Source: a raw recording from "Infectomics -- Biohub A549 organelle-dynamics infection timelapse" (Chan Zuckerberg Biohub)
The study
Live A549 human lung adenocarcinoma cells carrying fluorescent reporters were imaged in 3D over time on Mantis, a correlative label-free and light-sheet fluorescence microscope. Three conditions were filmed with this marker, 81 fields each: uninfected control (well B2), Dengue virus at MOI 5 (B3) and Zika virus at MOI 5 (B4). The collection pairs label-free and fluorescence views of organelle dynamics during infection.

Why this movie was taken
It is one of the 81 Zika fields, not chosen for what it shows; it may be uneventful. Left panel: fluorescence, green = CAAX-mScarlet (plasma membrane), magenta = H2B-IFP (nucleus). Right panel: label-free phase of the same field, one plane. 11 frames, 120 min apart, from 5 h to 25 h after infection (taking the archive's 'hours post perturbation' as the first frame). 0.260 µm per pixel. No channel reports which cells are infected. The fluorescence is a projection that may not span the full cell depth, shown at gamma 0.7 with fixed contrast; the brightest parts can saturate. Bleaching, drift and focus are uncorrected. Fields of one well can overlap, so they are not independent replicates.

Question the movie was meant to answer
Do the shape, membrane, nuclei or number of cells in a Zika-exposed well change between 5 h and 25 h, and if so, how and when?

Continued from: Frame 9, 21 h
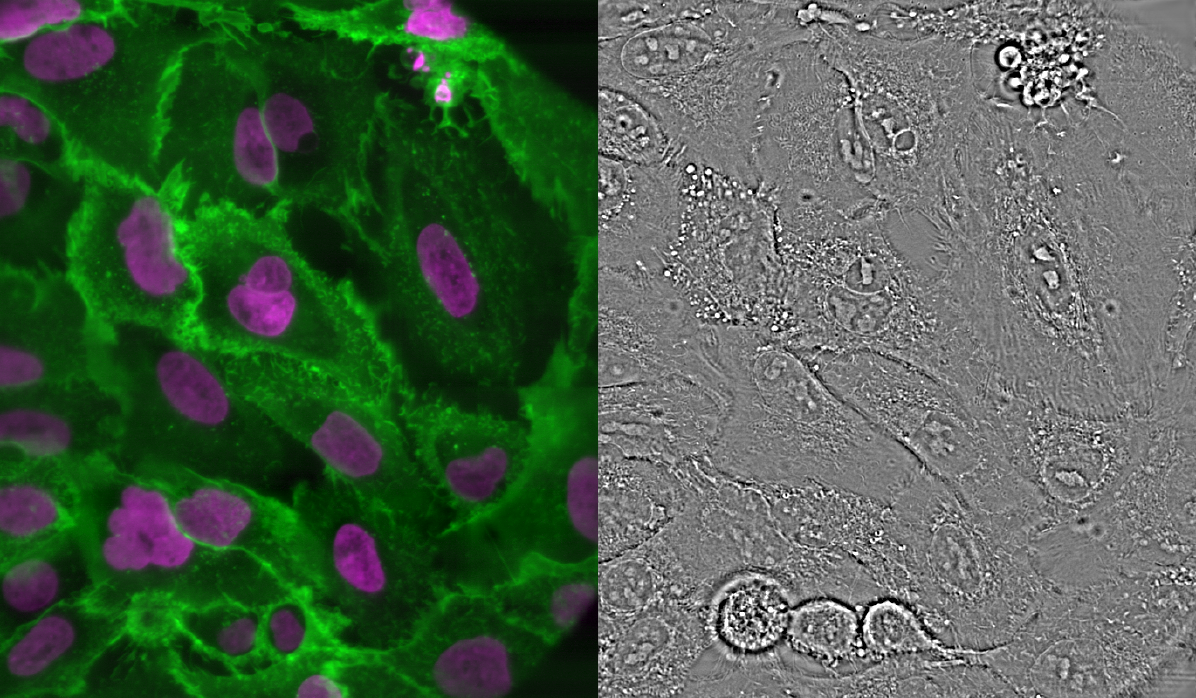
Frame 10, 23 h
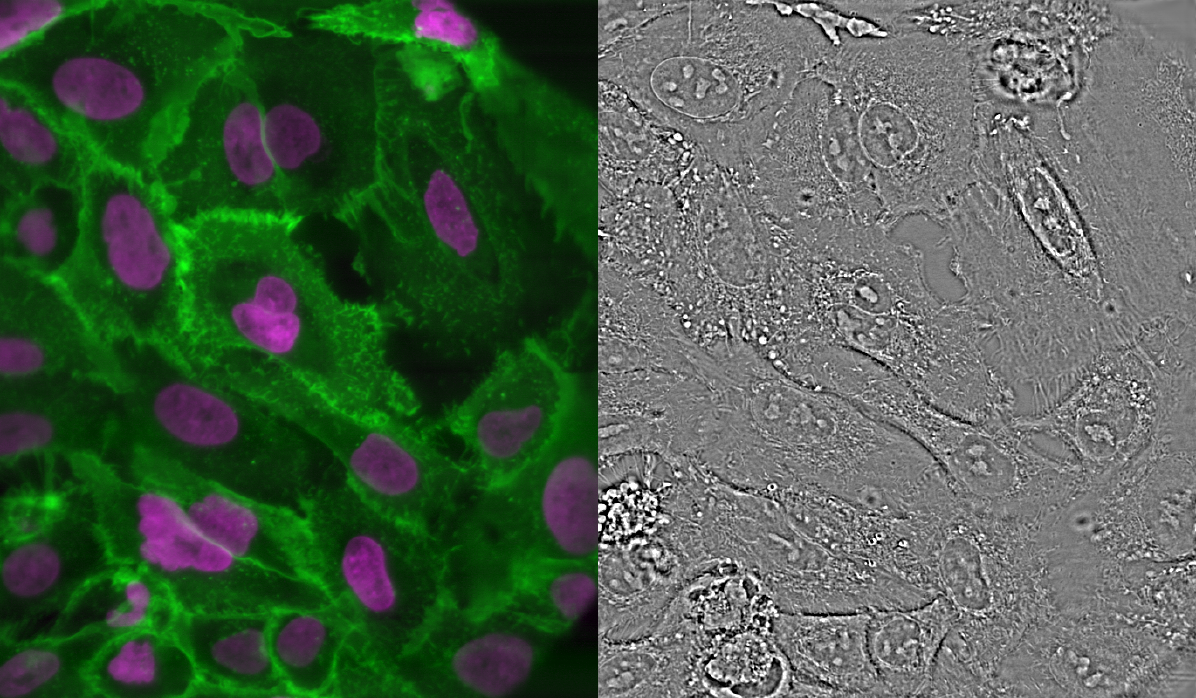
Division and death now sit side by side in the lower left of the sheet. At the left edge, where a spread cell's oval nucleus lay, a refractile, membrane-rich cluster now holds only faint H2B and that nucleus is missing, so the cell has probably died.

The granular sphere has given way to two rough, vesicle-filled bodies, one with a curved, knobbed nucleus and the other with a wedge-shaped one. Together their H2B nearly equals that of the bilobed nucleus seen before rounding at 17 h, which favours blebbing daughters of one mitosis over degenerating cells, though the knobs suggest untidy chromosome segregation. The adjoining pair has flattened with smooth nuclei, supporting recent division.

Elsewhere, the left neighbour has recovered a smooth nucleus and fewer vesicles, so its stress was reversible. The paired nuclei stay in contact under a spread, ruffled membrane, with the faint CAAX-mScarlet arc still between them, so a shared cytoplasm remains unproven. At the upper edge the bright H2B bodies have almost vanished from the debris. Just below it, the large flat cell's nucleus has shifted about 15 µm toward the debris and its thick body has narrowed, while a thin lamella still covers most of its former ground.

Local deaths at 23 h could fit Zika injury, but refractile debris and rounded cells also occur in uninfected fields, so this remains a guess.

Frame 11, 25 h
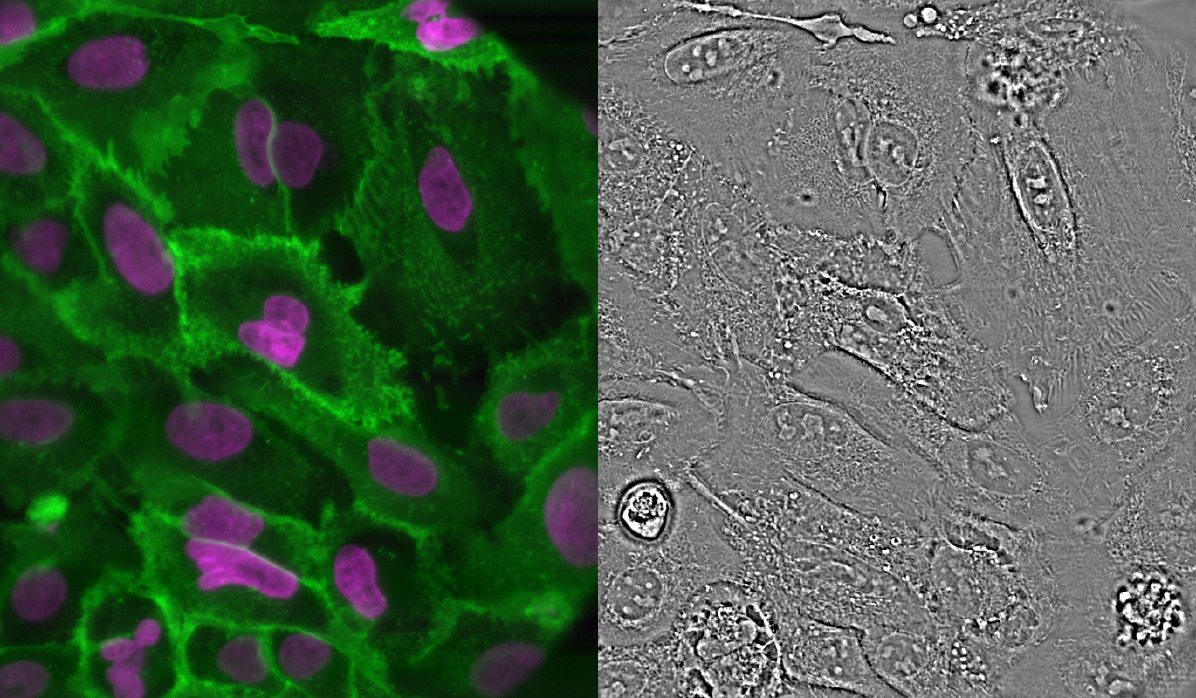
The dying cell at the left edge has collapsed. Its loose, membrane-rich cluster is now a compact, refractile sphere bright with CAAX-mScarlet, with only a speck of H2B beside it, strengthening the case for death. A third cell has probably died near the lower right edge: its small nucleus is gone, and in its place a refractile cluster coincides with a ruffled CAAX-mScarlet patch and a few faint H2B specks. Debris settling on a cell that moved away is less likely but possible.

The two rough bodies have drawn together into one granular outline with a chain of nuclear lobes, but a CAAX-mScarlet border still crosses it along the upper nucleus. Stacked sister cells remain at least as likely as failed cytokinesis. The deeply lobed nucleus has stretched along the membrane border pressing on it, as mechanical deformation predicts. The paired nuclei remain in contact, and the gap beside them has shrunk to roughly a third of its 23 h area as surrounding margins spread.

By 25 h, shape, nuclei and probably cell number have changed through local divisions and isolated deaths, without sheet-wide collapse. Attributing any of this to Zika requires an infection marker and scoring of many matched control fields.

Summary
A549 cells form an adhesive, motile sheet. Their shape reflects actomyosin tension balanced against adhesion, and division and death add and remove cells. Between 5 and 11 h, the cells exchanged neighbours and closed much of an early gap. Small, stressed cells beside it blebbed and recovered, and from 7 to 15 h a chromatin thread joined the nucleus of one of them to a neighbour's, taut at first and then slack; by 17 h it no longer spanned them. A lower cell rounded at 13 h and had probably divided by 15 h, with the likely daughters respreading by 17 h. The small stressed cell relapsed at 17–19 h. By 21 h, the two formerly bridged nuclei lay in contact inside one spread outline, where they remained at 25 h. Two more probable divisions followed in the lower group: one complete by 21 h, the other passing from condensing chromatin at 19 h through a sphere at 21 h to two rough bodies at 23 h. Three cells probably died: one at the upper edge by 21 h, with bright, condensed H2B bodies; one at the left edge at 23–25 h; and one near the lower right edge by 25 h. Most cells stayed spread, with intact nuclei.

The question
The movie answers the descriptive question partly and the Zika question not at all. Cell shape and membrane edges changed throughout. Nuclear lobing was already present at 5 h, was severe in one cell by 9 h, and was sometimes reversible. Probable divisions appear at 13–15 h, 19–21 h and 19–23 h; probable deaths appear at 21 h, 23–25 h and 25 h. Net cell number is uncertain because cells cross the field edges and debris can drift. The sheet did not collapse, and three late deaths are too few to establish a trend. Three uninfected fields also show divisions, rounded blebbing cells, refractile debris, deformed nuclei and nuclei pressed together across borders; strongly lobed or touching nuclei made up about 14% of nuclear outlines here and about 13% there, pooled over all frames. So nothing seen here is clearly peculiar to the Zika well, but single fields without an infection marker cannot exclude an effect. In other work, wild-type A549 cells kept their confluence through 6 days of Zika infection at a much lower dose, protected by RIG-I signalling (PMC7349056), so survival to 25 h does not argue against infection.

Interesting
1. A chromatin bridge (7–15 h) preceded two nuclei in contact within one outline (21–25 h). Late cytokinesis failure could link them, but fusion, overlap or engulfment also fit: a faint membrane arc persisted between the nuclei, and the small nucleus held much less H2B than its partner. Confidence in the bridge is high, in a shared cytoplasm moderate to low, in its origin low. Imaging every few minutes in full depth, with midbody and lamin markers, would distinguish these routes.

2. Nuclei deform where membrane borders press on them: the lobed nucleus had lengthened along one by 25 h, and two upper nuclei stayed apposed across a border from 15 to 25 h. Local compression is plausible, with moderate confidence; overlap or weak lamina could contribute. Control fields show similar apposition, so it need not involve infection. Full 3D stacks, lamin A/C staining and myosin inhibition in control and Zika wells would test this.

3. The small cell blebbed, smoothed and relapsed before joining its partner's outline, and its vesicle-filled neighbour also cleared, refilled and partly cleared again. This suggests reversible failure of membrane–cortex attachment rather than committed apoptosis. Confidence is moderate for the blebbing, low for the mechanism. Actin, ezrin and caspase reporters, with viral antigen staining afterwards, would test it.

